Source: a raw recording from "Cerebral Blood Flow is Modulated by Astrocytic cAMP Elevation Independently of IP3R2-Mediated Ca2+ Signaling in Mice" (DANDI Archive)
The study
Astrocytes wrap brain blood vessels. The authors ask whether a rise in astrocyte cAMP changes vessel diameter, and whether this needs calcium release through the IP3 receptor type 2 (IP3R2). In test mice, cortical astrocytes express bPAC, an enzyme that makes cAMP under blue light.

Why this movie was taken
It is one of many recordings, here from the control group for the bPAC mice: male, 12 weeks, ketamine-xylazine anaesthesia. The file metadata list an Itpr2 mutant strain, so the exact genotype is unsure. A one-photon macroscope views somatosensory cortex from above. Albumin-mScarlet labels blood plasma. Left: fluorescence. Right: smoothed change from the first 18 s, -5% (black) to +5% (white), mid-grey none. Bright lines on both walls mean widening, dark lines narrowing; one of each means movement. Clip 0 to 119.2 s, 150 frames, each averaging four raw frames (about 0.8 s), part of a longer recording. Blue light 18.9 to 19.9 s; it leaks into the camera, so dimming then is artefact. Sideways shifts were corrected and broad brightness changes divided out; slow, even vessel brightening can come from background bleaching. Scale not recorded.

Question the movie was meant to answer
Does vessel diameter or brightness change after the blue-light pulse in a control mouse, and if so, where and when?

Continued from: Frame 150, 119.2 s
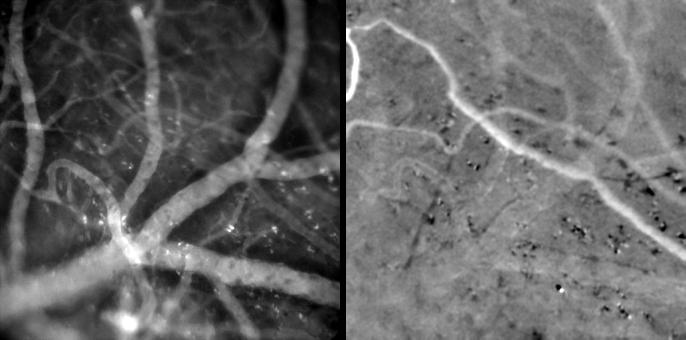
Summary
Surface arterioles set cortical blood flow through the tone of their wall muscle, and veins drain it largely passively. Albumin-mScarlet fills the plasma, so signal rises when a vessel holds more plasma, either because it dilates or because it carries fewer red cells.

The large veins rocked throughout with opposite-sign walls, which means displacement, and showed no sustained calibre change. The thin vessels, probably arterioles, varied separately. Before the light pulse (18.9–19.9 s), the arching vessel was bright and the looping vessel dark at 0.0 s, a short vessel at the field's edge brightened at 5.6 s, and the arch swung from dark at 8.0 s to bright at 10.4 s. Afterwards the looping vessel was bright at 20.8–24.8 s, dark at 45.6 s and bright again at 76.0–83.2 s. The long vessel crossing the right-hand vein's fork was weakly bright on and off from about 36 s, brightened steeply from 98.4 s and stayed at about 3% from 106.4 to 119.2 s. The arch's descending limb was intermittently dark over the same late period.

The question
The movie answers this partly. The large veins show no sustained diameter change: mean widths stay within about 0.5% of baseline from 20 to 40 s and 1.5% at the end. Thin-vessel brightness does change. The only change that starts just after the light is the looping vessel's, about 0.7% for 4 s without widening. Light alone can dilate surface arterioles in naive mice [PMC5290324], so a small light effect is possible, but a stronger, longer episode recurs at 76 s without light. The largest sustained brightening, in the long vessel and the edge vessel, rises steeply about 78 s after the pulse and exceeds anything in the baseline for its duration. Slow background bleaching explains such a local onset poorly. It is probably spontaneous, and its unchanged width gives no evidence of dilation; one recording cannot exclude a late local effect.

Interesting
1. The long vessel's contrast with its surroundings rises by roughly half to double while its width stays within about 6%. In a bPAC mouse from the same dataset, dilation of about 5% appears as paired bright walls. Here the signal peaks at the centre, so a higher plasma fraction is more likely than dilation. I am confident of the signal and moderately so of this reading. Two-photon line scans of diameter and red-cell flux, with repeats without light, would test it.

2. The arch's descending limb darkens (106.4 s) while the arch and the vessel crossing the left-hand vein stay bright up to their meeting point. Uneven red-cell division or local constriction could do this. My confidence is moderate for the pattern and low for the mechanism. Labelled red cells with simultaneous diameter measurement would separate them.

3. The veins reverse position at most 0.8 s steps, by different amounts in different places, and the timing flips at about 35–43 s. Undersampled breathing or heartbeat probably deforms the cortex. Motion is certain, its source likely. Faster imaging with respiratory and ECG recording would identify it.

